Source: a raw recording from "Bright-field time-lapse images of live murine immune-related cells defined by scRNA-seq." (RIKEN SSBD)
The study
The depositors filmed single live mouse cells in bright field, isolated them with an automated cell picker and profiled them by single-cell RNA sequencing, which gave each cell its type. One set covers three cell lines (T cell, leukemia, hematopoietic progenitor); the other covers primary blood CD4+ T, CD8+ T and B cells.

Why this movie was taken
It is one of many single-cell recordings collected to pair label-free images with a sequencing-defined type; it was not chosen for any event. This cell was typed as the leukemia line; the three lines were apparently imaged as a mixture (inferred from the file name). Greyscale transmitted light, Nikon Ti2-E inverted microscope, 20x objective, one focal plane; brightness is optical contrast and depends on focus, not a reporter. 30 frames, 1 min apart, 0 to 29 min. The 32 x 32 µm crop appears re-centred on the cell in each frame (inferred), so travel across the dish cannot be read and surroundings may shift. Frames were enlarged 4x (0.08 µm per pixel as shown) with fixed contrast; none were dropped or averaged. No treatment, stimulus or control is recorded; medium, temperature and substrate are unknown.

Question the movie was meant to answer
No specific question is recorded; descriptively, what are this cell's shape, outline and visible internal texture over 29 min, and do they change?

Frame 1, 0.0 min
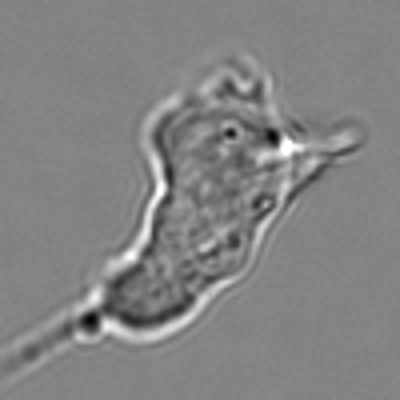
This is one mouse leukemia-line cell, typed by its transcriptome after filming, and the recording asks how its shape and internal texture behave when nothing is known to have been added. In other motile leukocytes, branching actin pushes thin membrane sheets forward, myosin II squeezes the cortex and rear, and adhesions decide whether that force moves the cell or merely stretches it. Nothing is labelled, so contrast comes from refractive index and focus; actin, myosin and adhesions must be inferred from shape.

The cell is already strongly polarised and spread rather than round. Its body is roughly 20 µm long and 9 µm wide, with thin, folded membrane ruffling at one end and a pointed protrusion beside it. The opposite end is smooth and rounded, and narrows abruptly into a straight process at least 8 µm long that leaves the field. That process is probably a tail or retraction fibre held at a distant adhesion, though one frame cannot exclude an extending protrusion or a link to another cell. The cytoplasm holds small dense or refractile granules, probably vesicles or lipid droplets, and no nuclear border is clear. The continuous outline suggests an intact cell, and the ruffles suggest active actin; whether it is migrating remains to be seen.

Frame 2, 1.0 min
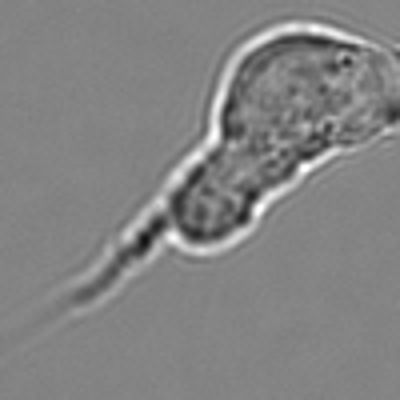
The cell reshapes its whole body within a minute, thickening toward the front and narrowing behind, consistent with actomyosin contraction squeezing the rear and displacing cytoplasm forward. The body is now a broad, smoothly domed lobe about 10 µm across, joined through a shoulder to a rear section roughly 6 to 7 µm wide, and its axis has swung closer to the line of the tail. That alignment suggests tension along the tail, although passive elastic recoil could also contribute.

The tail stays attached, with about 16 µm now visible. Because the view has shifted along the cell, this does not prove it lengthened. Its base is thick and carries dense material a few micrometres behind the body, where a single dense bead sat at the neck before; the body may be drawing away from it. The smooth dome replaces the earlier folded margin on that side, but the leading end lies outside the view, so whether ruffling continues there is unknown.

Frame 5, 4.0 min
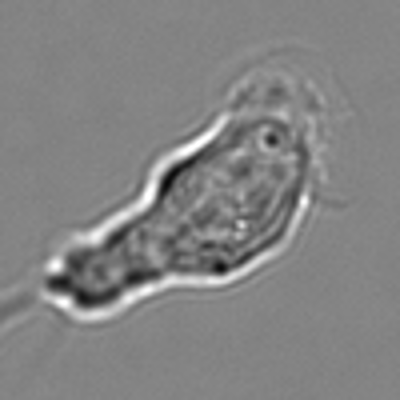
The cell is drawing the thick base of its tail into the body while keeping a broad, active front. The dense stretch behind the body shortens from about 10 µm to 6, then 4, and is almost gone by 4 min. This weakens my earlier suggestion that the body was drawing away from that material. Rear actomyosin contraction probably drives the uptake, helped by elastic recoil. A tail band about 2 µm wide still leaves the rear, with a second, fainter strand beside it at 4 min, so the tail has not visibly released, and re-centring prevents us telling whether the body moved forward or back toward the tail.

The body bends sharply at 3 min, then straightens within a minute into a club about 23 µm long. With the front back in view, a thin, folded sheet spreads several micrometres beyond the thicker body, consistent with a lamellipodium built by branching actin. A round, dense inclusion with a pale rim stays near the front, where a matching one already lay at 0 and 1 min; it could be a vesicle or a nucleolus.

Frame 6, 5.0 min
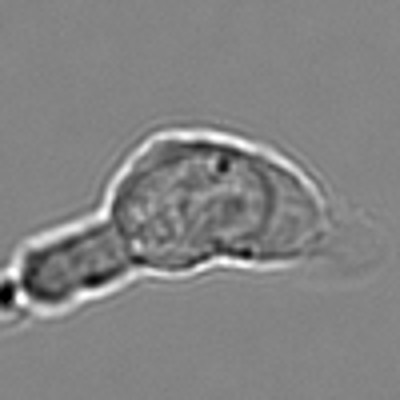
The cell turns its front and separates into a wide forward lobe and a narrow rear, as in the uropod-bearing shape of many migrating leukocytes. The front lobe is now about 17 by 11 µm and meets the rear at a sharp shoulder. The rear is about 8 µm long and 4 to 5 µm wide, probably narrowed by cortical actomyosin, although tension from the tail could help.

A curved border now encloses a rounded, finely textured region about 12 µm long, probably the nucleus, lying just ahead of the constriction. Clearer, granule-poor cytoplasm fills the tip beyond it, and a faint thin sheet extends a few micrometres further, suggesting that actin-driven protrusion has reoriented with the turn. The dense inclusion lies inside this border, but now to one side and well behind the tip. A nucleolus fits, though an overlying vesicle is not excluded.

A dense bead sits on the tail just behind the body, so the uptake I described at 4 min was not complete.

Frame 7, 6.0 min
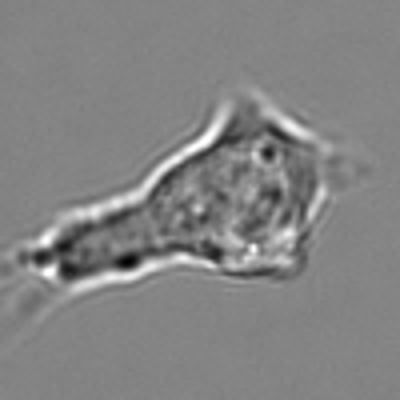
The cell gives up its single rounded front and pushes out in several directions at once, while its rear stays almost unchanged. The front lobe shortens from about 17 to 14 µm and widens into an angular fan. A blunt projection rises from one flank, a small thin sheet leaves the leading edge, and a low bulge forms at the opposite corner. This probably reflects competing sites of actin assembly, with membrane pulled taut between them, as when a leukocyte tests new directions. The weaker edge contrast at the lower corner suggests local flattening, though focus could contribute.

The rear remains about 8 µm long and 5 µm wide, and a dense spot on its margin keeps its distance from the rear end, so this part behaves as a stable cortical compartment. The beaded tail persists beside a second, fainter strand, suggesting more than one rear attachment.

The clear tip and closed curved border are gone, so the nucleus can no longer be outlined. The dense inclusion now lies nearer the front, its identity still open.

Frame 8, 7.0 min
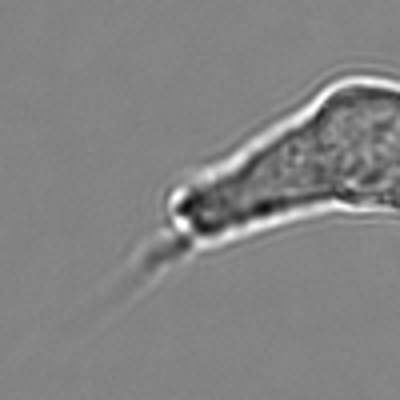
The cell extends its narrow rear, probably by squeezing cytoplasm forward while tension along the tail helps hold the back thin. The section behind the shoulder grows from about 8 to 13-14 µm and now tapers from about 7 µm wide to 4 µm at its end. If the dense spot on the rear margin is the same one, it still lies about 6 µm from that end. The lengthening is therefore mostly ahead of it, where the bulky lobe was, while the rear cortex keeps its arrangement.

The rear attachments also reorganise. The beaded strand and the fainter one beside it give way to a single tail about 2 µm wide, leaving one corner of a rounded rear. The strands may have merged, or the beaded one may have detached and been absorbed. The cell still has a tail, so rear release is at most partial.

The visible flank is smoothly domed, but the leading end is out of view, so the fate of the competing projections and any overall elongation remain unknown.

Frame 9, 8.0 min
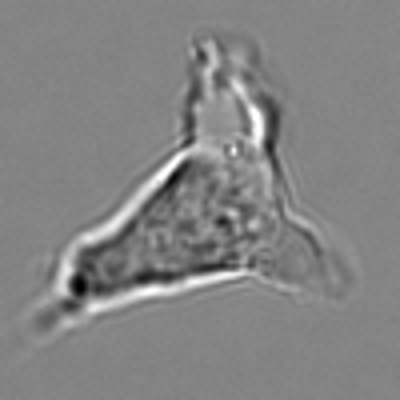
The cell now drives two separate fronts, probably from rival sites of branched actin assembly pulling its broad end apart. One protrusion is about 8-9 µm long and 6 µm wide at its base, ending in a folded, ruffling tip. The other is a thinner sheet reaching about 6 µm to the opposite side. Both are nearly granule-free, as expected where an actin meshwork excludes organelles. They may have grown from the projections seen at 6 min, but the front was hidden at 7 min. The edge contrast reverses along the ruffled protrusion, so it may be lifted or differ in thickness from the body.

The granular body between them becomes a wedge, and the shoulder behind it straightens into a taut edge, suggesting tension between the fronts and the anchored rear. The rear itself changes little: the tail persists and the marginal dense spot stays 6-7 µm from the end. No single direction has won, and the nucleus still cannot be outlined.

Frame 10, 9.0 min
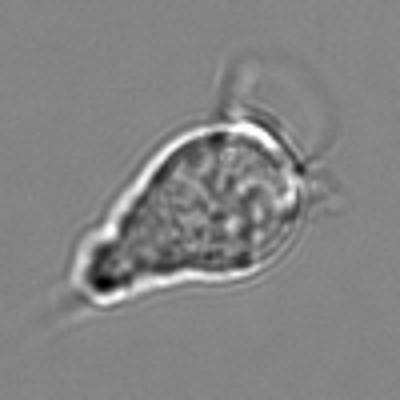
The cell pulls in both rival fronts and gathers into a compact pear, probably because their actin meshworks disassembled or lost their grip while cortical myosin drew the front round. Within a minute, the thick ruffled protrusion and the broad sheet opposite it give way to a convex dome about 12 µm across, packed with granular cytoplasm. The straight edges between protrusions now bulge outward, so the pull from the fronts has probably eased.

Protrusion has not stopped: a faint flap about 4-5 µm long, a very thin curved veil and a small frayed tuft extend beyond the dome. They could be new lamellipodia or remnants of the old ones; the veil is out of focus, so it may be lifted, and part may be diffraction.

The rear pinches into a rounded knob 4-5 µm wide, holding dense material at its end, while the tail loses its thick, dense base and fades to a thin strand. Tail material was probably absorbed again, but the attachment persists. Neither front clearly won.

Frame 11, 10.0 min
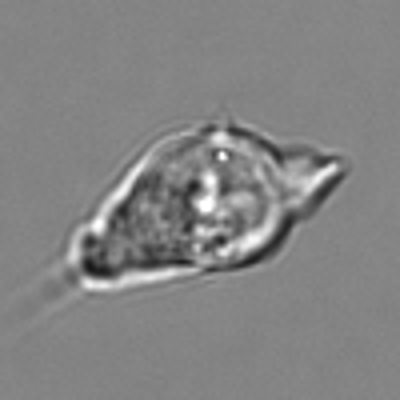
The cell concentrates for the moment on one main front: a granule-poor wedge about 6 µm long and 5 µm wide at its base now projects from where the frayed tuft stood. The flap has shrunk to a spike of 1-2 µm and the veil is gone, so those were probably short-lived, while the tuft may have marked where branched actin was regrowing. The wedge lies almost opposite the tail, giving the cell one front-rear axis, though a single frame cannot show whether it will hold. Its folded, sharply edged tip suggests a ruffle standing partly off the substrate.

Edge contrast reverses around the front half but not the rear, so the front has probably risen or thickened relative to the anchored back. The strongly refractile bodies now in the front half may therefore be existing vesicles or lipid droplets brought into different focus, rather than new ones.

The rear knob merges more smoothly with the body, and the tail again appears as a straight band about 2 µm wide; its thinning at 9 min, and my inference that it was absorbed, may have been partly focus.

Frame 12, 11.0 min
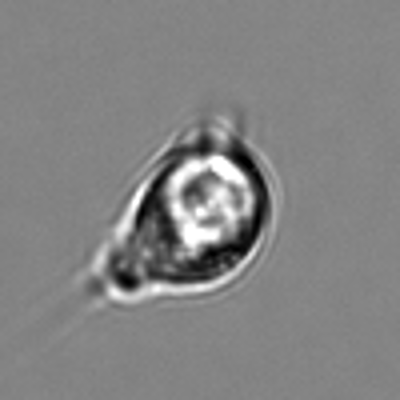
The cell pulls its single front back in and gathers into a compact teardrop about 17 µm long and 11 µm wide. The granule-poor wedge is gone within a minute, so that front was only another short-lived attempt. Its actin probably disassembled or failed to hold the substrate while cortical myosin contraction and membrane tension rounded the body, much as at 9 min.

The outline now has similar edge contrast nearly all round, and a strongly refractile ring about 7 µm across has appeared inside. Both suggest that the front has thickened into a dome acting as a lens; the ring need not be the nuclear border, and granules beneath it are masked. A small blurred tuft remains near the earlier spike, perhaps a raised ruffle and a site of renewed protrusion.

The pinched rear still holds dense material and its tail, and the body points closer to the tail's line. The rear anchor thus outlasts each front.

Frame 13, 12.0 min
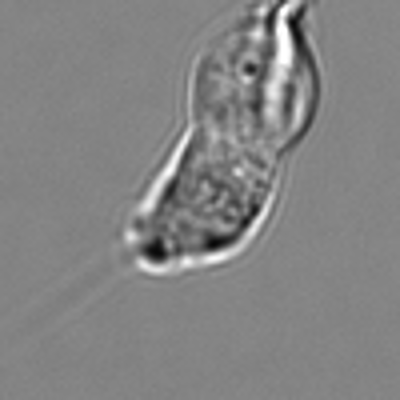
The cell breaks out of its compact shape and re-extends, probably because new actin assembly drives the front out and contracting rear cortex pushes cytoplasm into it. It goes from about 17 µm to at least 24 µm long in a minute, with the tip reaching the edge of the view. The extension lies on the side where the blurred tuft stood, consistent with renewed protrusion there.

A waist about 7 µm wide separates a granular rear from a front lobe about 10 µm across. A refractile ridge runs some 9 µm along this lobe into a narrow, folded tip. It may be a membrane fold, or the step between thick cytoplasm and a thinner flank.

The 7 µm ring vanishes as the cell elongates, supporting a lens effect of the domed body rather than a nuclear border. A dense, pale-rimmed inclusion is visible again at the front, probably the one seen earlier. The rear keeps its dense material and faint tail, so the anchor still holds.

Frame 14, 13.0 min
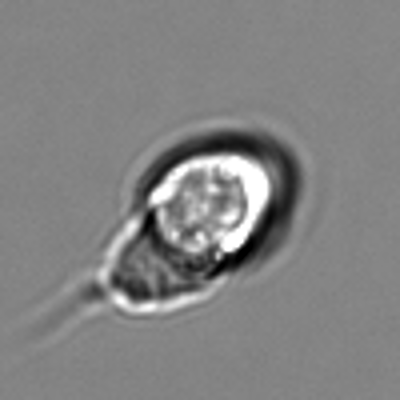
The cell collapses its long extension and rounds up its front, probably as actin protrusion fails and cortical myosin and membrane tension pull the front back toward the anchored rear. Within a minute it shortens from at least 24 µm to about 18 µm; the waist, refractile ridge and folded tip give way to a smooth dome about 12 µm wide. The collapses at 9 and 11 min were similar, so the cell repeatedly extends and fails to hold its front, though one-minute sampling cannot give the true period.

The refractile ring returns as the front rounds, strengthening the lens explanation. Edge contrast differs sharply between dome and rear, so the front has probably thickened and lifted, while the wedge-shaped rear, about 7 µm long, stays flatter and attached. No clear new protrusion is visible.

The tail persists and its base looks denser, perhaps from cytoplasm pushed into it or from changed focus. The rear knob's small bead is no longer distinct.

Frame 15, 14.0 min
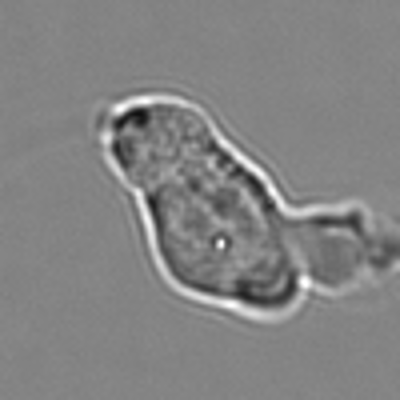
The cell re-extends after the collapse, but with its body axis swung by roughly 80°, probably because new actin assembly and adhesion took hold on a different flank. It lengthens from about 18 to 22 µm, not counting a granule-poor protrusion about 6 µm wide at its base that reaches at least 8 µm to a folded tip leaving the view. A tight, dark fold at the neighbouring corner may be a second ruffle or a bulge.

The refractile ring and the contrast step between front and rear are gone, so the dome has probably flattened back toward the substrate. Faint curved borders again suggest the nucleus behind the protrusion. The small inclusion now has a refractile centre and dark rim; it may be the earlier one at a different focus.

The tail is barely visible, but it too has turned, by about 15° in the same rotational sense as the body. If its far end is fixed, the cell has therefore both pivoted on its rear and begun to swing that rear sideways around the anchor; a replaced tail strand is also possible. The tail's dense base is gone, perhaps drawn into the dark cap at the rear; focus could also contribute.

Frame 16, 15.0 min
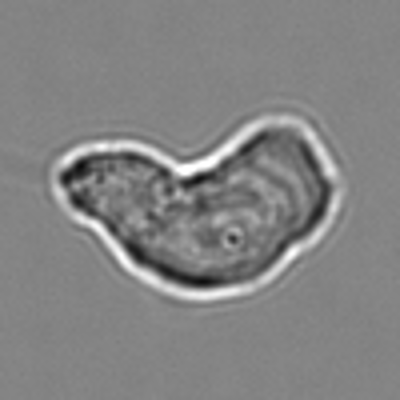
The cell turns further as a whole, converting its narrow protrusion into a broad, blunt front and bending into a bean, probably because actin assembly spread sideways while cytoplasm and perhaps the nucleus flowed into the new direction. The body still spans about 22 µm, but the folded tip and dark corner fold are gone, and the front is now about 9-10 µm across. Unlike the collapses at 9, 11 and 13 min, the cell has not rounded up, so this looks more like turning than failed protrusion. The inner side of the bend may mark the old corner between body and protrusion.

The tail is only a trace, yet it has turned by a further 35-40°, making about 50° since 13 min. If it is the same strand held at its far end, the rear has swung sideways around the anchor by several micrometres, real displacement that re-centring otherwise hides. A new or shifted strand cannot be excluded.

Granules crowd the rear and bend, while the front tip stays clearer. Concentric curved lines behind that tip may include a nuclear border or membrane folds. The inclusion reverses contrast, so it lies at a different depth relative to focus; a droplet or vesicle now seems likelier than a nucleolus. The dense rear cap persists.

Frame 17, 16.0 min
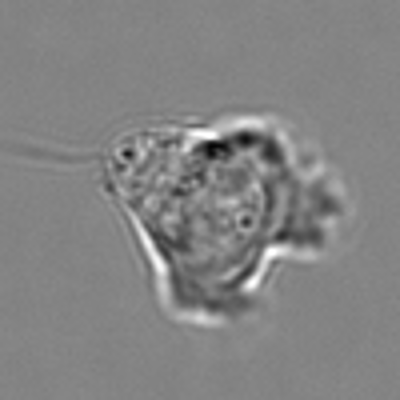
The cell loses its bean shape and splits its leading side into two rival fronts. The body shortens and broadens into a wedge. A ragged, granule-poor ruffle now reaches about 5 µm ahead, roughly opposite the tail, and a blunter lobe about 4 µm long pushes out from the flank. Branched actin is probably assembling at both sites. The straight edge from rear to flank lobe and the sharp notch between the fronts suggest a cortex pulled taut between them, much as at 8 min.

The tail is plain again, about 2 µm wide, and lies within about 10° of its direction at 15 min, so the rear anchor probably persisted and the tail's near-disappearance was probably focus. The dense rear cap now resolves into separate granules, suggesting a flatter rear, though focus may contribute.

A curved border just behind both fronts partly encloses a rounded region about 10 µm across, plausibly the nucleus. The inclusion lies within its outline, but could be a vesicle above or below it.

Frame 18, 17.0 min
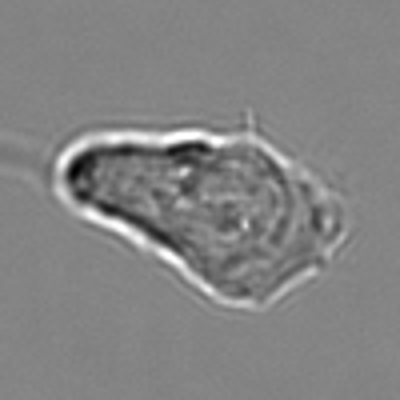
The cell merges its two rival fronts into one broad, angular leading edge and returns to a tapered front-rear shape, probably because actin assembly, or membrane pulled taut, filled the notch between them. The body lengthens from about 20 to 23 µm. The ragged ruffle becomes a flatter tip with a small folded or ring-like structure, and the flank lobe survives only as a corner. Unlike the rounding at 9, 11 and 13 min, the front stays spread and straight-edged, so adhesions probably still hold it.

The rear narrows to a smooth lobe about 6 µm wide, consistent with cortical myosin squeezing it, perhaps with tension from the tail. A spike about 2 µm long marks a front corner; it could be a filopodium or a retraction fibre left by withdrawn membrane.

The inclusion reverses contrast while keeping its place inside the curved, probably nuclear border. Focus has therefore shifted, so the rear's stronger edging and the tail's blurred, wider look do not prove thickening. The tail remains in line with the rear.

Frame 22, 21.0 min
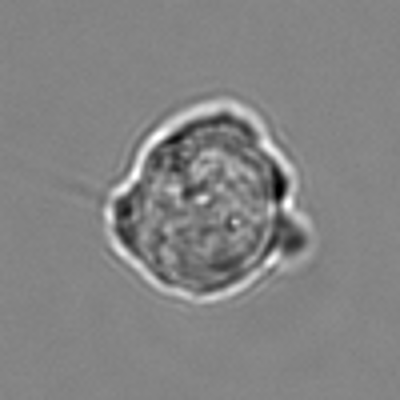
The cell loses its front-rear shape and becomes nearly round, probably because cortical myosin contraction outpaces actin protrusion and weak adhesions let go. The body still spans 23-24 µm up to 19 min, then shortens to about 16 by 15 µm in two minutes. Unlike the earlier collapses, this one takes in the narrow rear too, leaving a stub about 4 µm wide, so the rear is less permanent than I suggested.

The tail changes as well. Its thick band gives way at 18 min to a dense bulb 2-3 µm across just behind the rear, cannot be made out at 19 min, and is only a faint, thin strand at 20 and 21 min. The thick tail material was probably drawn into the rear while a thin tether stayed, although brief release and a new strand cannot be excluded.

The front first extends as a granule-poor lobe, which by 19 min is a smooth knob about 6-8 µm across behind a sharp neck. That resembles a pressure-driven bleb, though a lifted actin-filled lobe is possible. By 20 min two ragged projections replace it; now one knob of about 2-3 µm remains. Its shrinkage and the continuous outline do not suggest lysis, but early stress cannot be excluded.

A curved, probably nuclear border of about 10 µm, with the inclusion within its outline, now occupies much of the cell.

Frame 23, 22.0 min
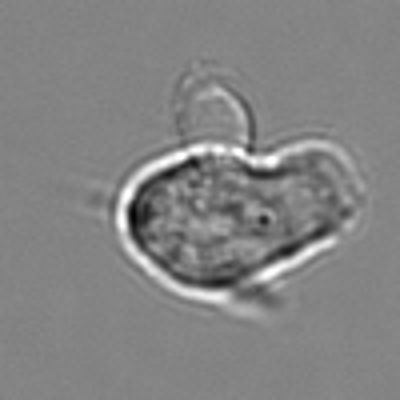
The cell breaks its rounding within a minute and repolarises, probably because branched actin restarts at several sites while cortical contraction pushes cytoplasm into the one that yields most. The body lengthens from about 16 to 20 µm, sending a blunt lobe filled with granular cytoplasm out opposite the tail, beyond a notch on one flank. This quick recovery makes the early stress I raised at 21 min less likely.

Beside the notch, a clear flap about 6-7 µm long and wide spreads from the flank. Its lack of granules, faint interior and ragged edge suit a thin lamellipodial sheet, partly folded, better than a pressure-inflated bleb, though a bleb is not excluded. A blurred flap on the opposite flank may be a lifted ruffle or what remains of the earlier knob.

The narrow rear stub has merged into a smooth, rounded back, but a faint tail with a dense spot persists, so release is still not visible. The inclusion reverses contrast again, probably from a focus shift, and the nuclear border is no longer clear.

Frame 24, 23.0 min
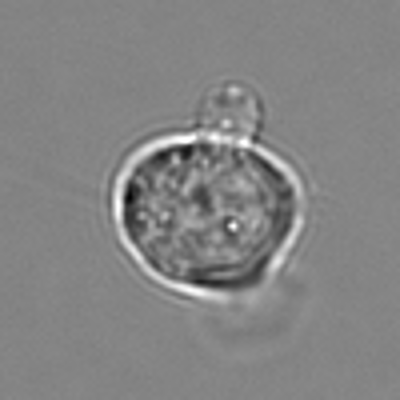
The cell withdraws the blunt front it pushed out at 22 min and rounds up again, so that repolarisation did not last. Cortical myosin and membrane tension probably outcompeted front assembly and adhesion: the body shortens from about 20 to 15 µm, and the notch disappears as granular cytoplasm is gathered back.

The clear flank flap persists but shrinks and rounds into a knob about 5 µm across, now holding a few small refractile spots. This weakens my preference for a thin sheet and makes a bleb more plausible, with contraction perhaps pushing cytoplasm into it; a folding, retracting ruffle is still possible. On the opposite flank, the blurred flap becomes a wider, very faint veil reaching about 4-5 µm, probably a lifted ruffle.

The inclusion reverses contrast again, signalling a focus shift. Curved lines near the former front may be a nuclear border or cortical folds. Only a trace of tail remains, so weakened anchoring is possible, but release is not established. The outline remains continuous, giving no sign of lysis.

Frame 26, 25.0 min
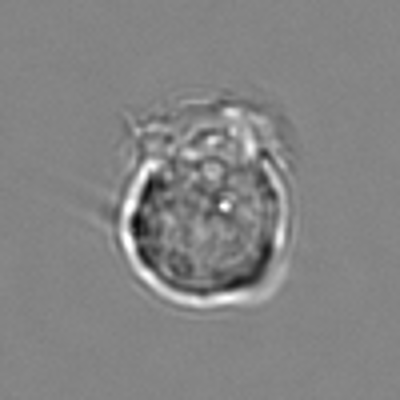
The cell breaks the symmetry of its rounded state by concentrating protrusion on one side, probably because branched actin regrows across a broad patch of cortex while the opposite protrusion is withdrawn. At 24 min the body is almost spherical, about 13-14 µm across. The rounded flank knob has shrunk to a frayed tuft, and a smooth, granule-free knob about 6 µm wide stands where the faint veil was. By 25 min only a faint crescent remains there. Blebs in other cells swell within 10-30 s and are drawn back by a re-formed cortex over 1-2 min (PMC4632591); this rise and loss fits that timing, so my reading of the veil as a lifted ruffle is now less certain.

Around the tuft, a folded, ruffling front about 12 µm wide now reaches 5 µm beyond the body, which itself stays round and about 13 µm wide. The front's interrupted bright edge probably marks a thinner margin rather than rupture. A rounded, pale body about 2 µm across beneath the folds could be a macropinosome, but its uptake was not seen.

The tail reappears as faint strands from a dense cortical patch, so anchoring persists, roughly at right angles to the new front.

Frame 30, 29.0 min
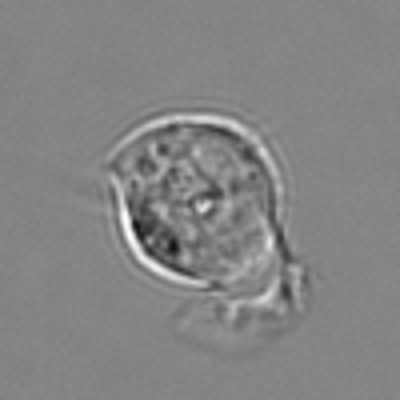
The cell keeps replacing one short-lived front with another on the side away from its tail, while the body between them returns to a near-sphere. The folded front of 25 min becomes a smooth cap with a thin side strand at 26 min, and by 27 min the body is again about 13-14 µm across. A clear knob about 5 µm wide then sits roughly opposite the tail; at 28 min a lobe with a thick, folded edge stands on one flank, and by 29 min the front is on the other. From 27 min these fronts jump by about 80-120° from minute to minute, back and forth, rather than creeping round. That suggests actin assembly restarting at separate sites, though front movement between frames could be missed.

By 29 min the body stretches to about 18 µm and tapers into a ragged fold and a faint sheet reaching 4-5 µm, more like a lamellipodium than a bleb. The rear comes to a corner where the faint tail leaves, suggesting tension through a persisting anchor. The inclusion remains refractile, but the possible macropinosome cannot be followed. The cell ends intact and polarised; over 29 min no front proved lasting, and net migration remains unknown.

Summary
This leukemia-line cell behaves as an active cortex tethered at one end. Branched actin probably pushes out thin fronts, while cortical myosin and membrane tension pull them back toward a rear tail. At 0 min the cell is polarised, with a ruffling front and a thick tail. By 4 min it has drawn in most of the tail's dense base, and at 7 min its rear is long and narrow. Rival fronts appear at 8 min. The cell then alternates between extension and collapse: compact at 9, 11 and 13 min, at least 24 µm long at 12 min, and swung by about 80° at 14 min. Its tail turns the same way, by about 50° from 13 to 15 min. A wide, tapered shape holds from about 17 to 19 min, while the thick tail shrinks to a bulb and then a thin strand. The cell rounds, including its rear, by 21 min, and stays mostly compact, sending short-lived flaps and bleb-like knobs from changing sites on its free side. It ends at 29 min about 18 µm long, with a folded front and faint sheet. No front lasted, yet thin tail strands were still visible at the end.

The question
The movie answers the descriptive question partly. Shape and outline clearly change: the cell goes from elongated and ruffling (0 min) to tapered (7, 17 min), waisted (12 min) and nearly round (21, 24, 27 min), then modestly polarised (29 min), often changing within a minute. The outline stays continuous, apart from faint contrast at thin margins. Internal texture is granular throughout, with clearer protrusions and a recurring inclusion; its contrast rises in the domed, refractile frames around 10-13 min but shows no clear lasting trend. A probable nuclear border shows only at times, as at 5 and 17 min. Focus shifts limit any finer reading of texture. Front ends lie outside some views, and re-centring hides migration. One untreated cell cannot define its type.

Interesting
1. The tail outlasts every front and holds nearly one direction until 13 min, swings by about 50° within two minutes, then holds its new direction closely. If its far end is fixed, the cell was carried sideways around an anchor. The swing is clear; that it is one strand is less so, because the tail is faint at 14-15 min and lost from view at 19 min. Neutrophils whose rear contraction is blocked stay held by a thin, anchored tail (PMC3808352), but a link to another cell is also possible. Wide-field filming with adhesion imaging, then laser-cutting the tail, would test whether it recoils and whether fronts then persist.

2. The cell becomes more compact: its mean span falls from about 28 µm in the first ten frames to 19 µm in the last ten, and smooth knobs join the ruffles. In T cells, rising RhoA/ROCK signalling can replace lamellipodia with blebs and frequent turning (PMC2808253); weaker adhesion, light stress or cooling could also do this. One other recording of this line rounds up too, another does not, so the trend is not universal. Lifeact and myosin reporters, myosin inhibition and lower light doses would separate these causes.

3. One inclusion appears dark from 0 to 6 min, flips repeatedly between 12 and 22 min, and is bright from 23 to 29 min, as the cell stays compact. At several flips the outline keeps its contrast, so the inclusion may have moved in depth, perhaps lifted as the cell rounded; a small focus shift is not excluded. A droplet or vesicle is likely, but its identity and continuity are uncertain. Z-stacks with lipid, endosomal and nuclear dyes would decide.

